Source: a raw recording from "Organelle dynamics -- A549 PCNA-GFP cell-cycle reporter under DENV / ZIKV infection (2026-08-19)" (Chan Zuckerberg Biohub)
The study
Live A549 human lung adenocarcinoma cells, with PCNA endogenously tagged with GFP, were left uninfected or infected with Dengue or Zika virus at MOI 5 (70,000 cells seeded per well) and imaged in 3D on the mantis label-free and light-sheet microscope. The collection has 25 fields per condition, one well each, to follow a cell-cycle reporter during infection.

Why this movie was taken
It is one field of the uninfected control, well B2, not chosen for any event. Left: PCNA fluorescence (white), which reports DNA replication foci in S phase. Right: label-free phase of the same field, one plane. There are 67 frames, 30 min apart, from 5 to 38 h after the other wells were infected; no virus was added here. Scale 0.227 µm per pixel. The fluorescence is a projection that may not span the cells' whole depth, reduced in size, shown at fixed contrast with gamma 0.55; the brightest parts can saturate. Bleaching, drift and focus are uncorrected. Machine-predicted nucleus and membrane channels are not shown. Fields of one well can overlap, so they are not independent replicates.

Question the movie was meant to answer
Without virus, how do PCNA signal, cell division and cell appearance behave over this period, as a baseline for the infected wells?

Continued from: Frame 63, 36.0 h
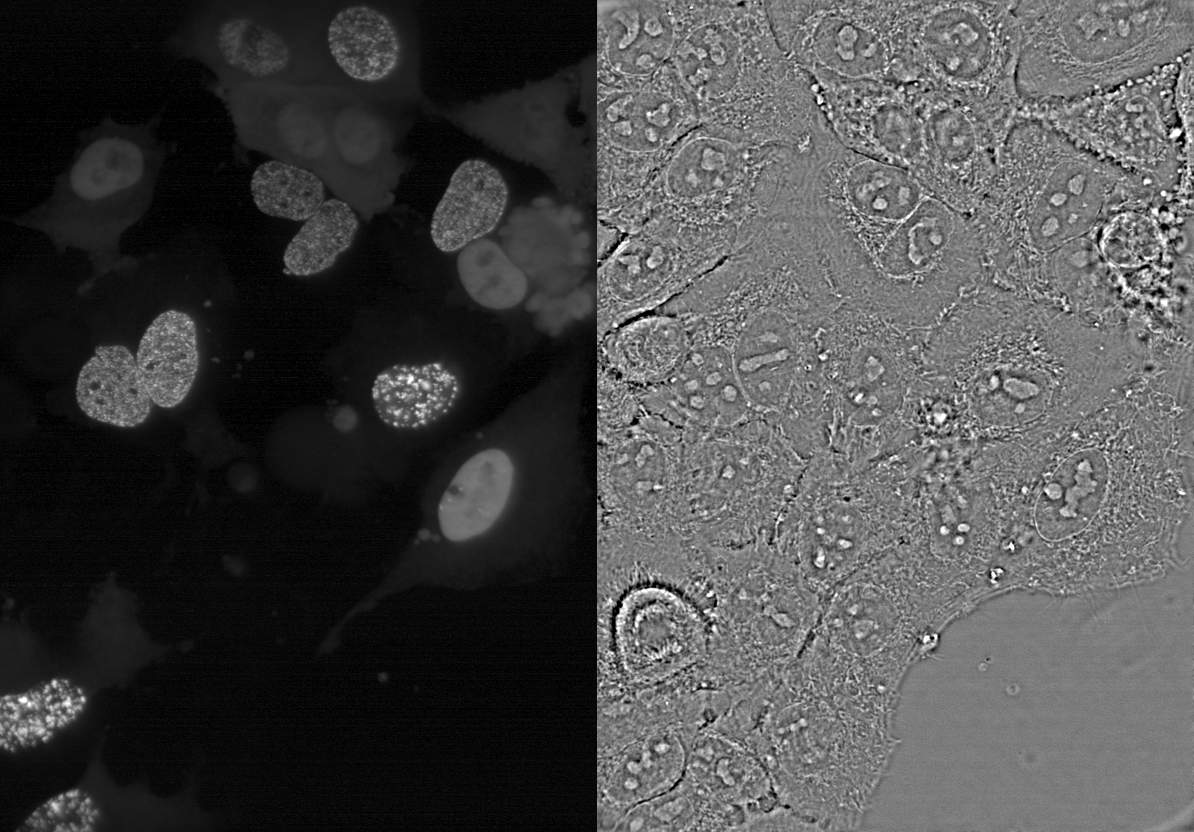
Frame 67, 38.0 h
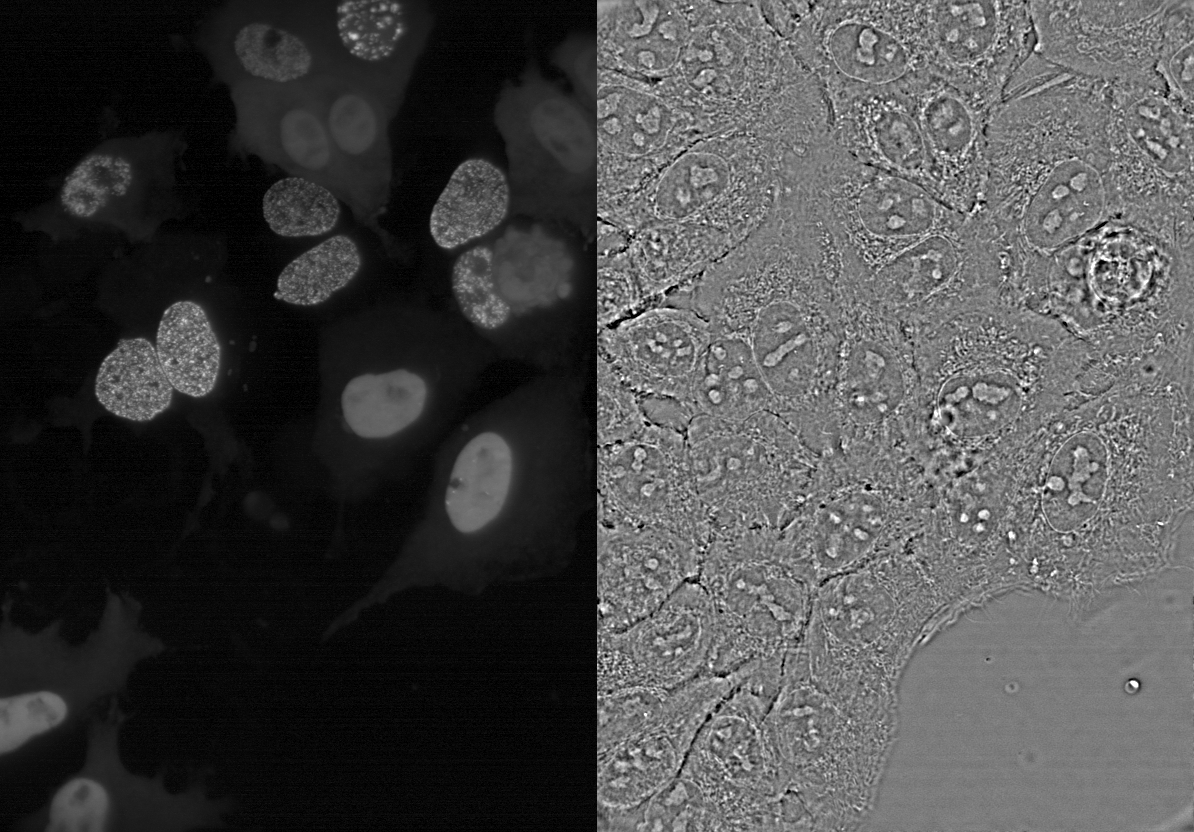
Three nuclei complete S phase as two others begin it. The lone central nucleus thins to sparse clumps by 36.5 h and is smooth by 37.0 h, after about 15 h of replication, as clamps unload from the last heterochromatin. The two lower-left nuclei become smooth by 37.0 and 37.5 h, so they stayed within about half an hour of each other through an S phase of about 16 h. The topmost nucleus reaches late-S clumps. The central pair, 16 h after starting, and the left pair, 12 h after, are still full of foci.

The right cell's lower daughter finally gains foci at 37.0 h, about 23 h after division and 9 to 10 h after its sister. It had a long G1 or temporary quiescence, not the lasting arrest I suggested. The upper-left cell's second daughter also enters S, with faint points at 37.0 h and clear foci by 37.5 h, some 2.5 to 3 h after its sister.

The sheet-edge cell remains in G2 after 6 h. The dying mitotic cell contracts into a compact ball, still holding PCNA; the right cell's lower daughter has its nucleus bent around it and may be engulfing it. At the left, GFP-negative cells round and flatten again, probably dividing. This uninfected baseline therefore includes continued cycling, variable phase lengths, failed partition and occasional death.

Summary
These A549 cells run unsynchronised cell cycles, and PCNA reports each step. Clamps load onto DNA as many small foci in S phase, gather into coarse late clumps, then unload, leaving smooth G2 nuclei. At envelope breakdown PCNA fills the cell, and daughters re-concentrate it over about an hour or more.

A cohort already replicating at 5 h finished S by about 10 to 11.5 h. Four of its cells entered mitosis at 12.5 to 13.5 h and the fifth at 16.5 h. Two of these divisions, around 13 to 15 h, apparently each left paired nuclei and a large nucleus-free lobe, plus a smaller fragment. Both lobes died, at 27 and 29.5 to 30 h. The fifth cell stayed rounded without cleaving for about 16 h, then probably died.

Cells entering S at 10 to 12 h took about 14, 15 and 20 h to replicate, and two divided at 29.0 to 29.5 h. One was followed through a whole cycle, born near 6 h and dividing near 29 h, with G1 about 4 h, S 14 h and G2 4 h; its daughters entered S by 34.5 and 37.5 h. Other second-generation nuclei began S from 21 h onward. PCNA-positive nuclei rose from nine to about sixteen, although drift moved some across the field's edge.

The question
The movie answers it partly. Without virus, PCNA cycles between smooth and focal states throughout (5.0, 13.0, 21.0, 27.5 and 38.0 h), and the cells keep dividing to the end. Healthy cells stay flat with distinct nucleoli, round for about an hour at mitosis, and re-spread. The baseline also includes apparent failed partition (21.0 h), vesicle-filled dying cytoplasm (27.5 h) and a prolonged mitosis ending in probable death (21.0 to 38.0 h), so none of these alone indicates infection. Another field of this uninfected well already held a cell with three nuclear bodies at 5 h, so abnormal nuclei are not confined to this field or to late times. Rates cannot be set from so few reporter-positive cells, with edge losses and many GFP-negative neighbours. Nor has an infected field been compared.

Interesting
1. Two neighbouring divisions, about an hour apart, seemingly left both nuclei on one side. The cause could be spindle mispositioning, cortical instability or light damage. I am fairly confident that the lobes lacked nuclei, less so that each nuclear pair shares one cell, and do not know the cause. Membrane, tubulin and chromatin labels, at varied light doses, would test it.

2. Timing of S entry between sisters varies widely. The laggard's daughters, apparently separate cells, started together at 20.5 to 21 h, while other sister pairs differed by about 1.5 h, 3 h and 9.5 h. Paired nuclei started together at 22 and 26 h, which fits shared cytoplasm but does not prove it. In another cell line, most sisters differed in G1 length despite nearly equal inherited cyclin D1 (PMC5464964), so unequal DNA damage or later signals could separate them. The timings are clear, the cause is not. A CDK2 sensor, p21 reporter and membrane marker across many pairs would help.

3. S phase lasted about 14 to 20 h, against about 9 h on average in MCF10A cells, where mitosis takes under an hour (PMC5077699). One nucleus in another uninfected field of this well also took about 16 h, so the slowness is not unique to this field. Replication stress, tagged PCNA or phototoxicity could contribute. EdU pulses in unimaged and untagged cells, γH2AX staining and a spindle-checkpoint inhibitor would separate these.

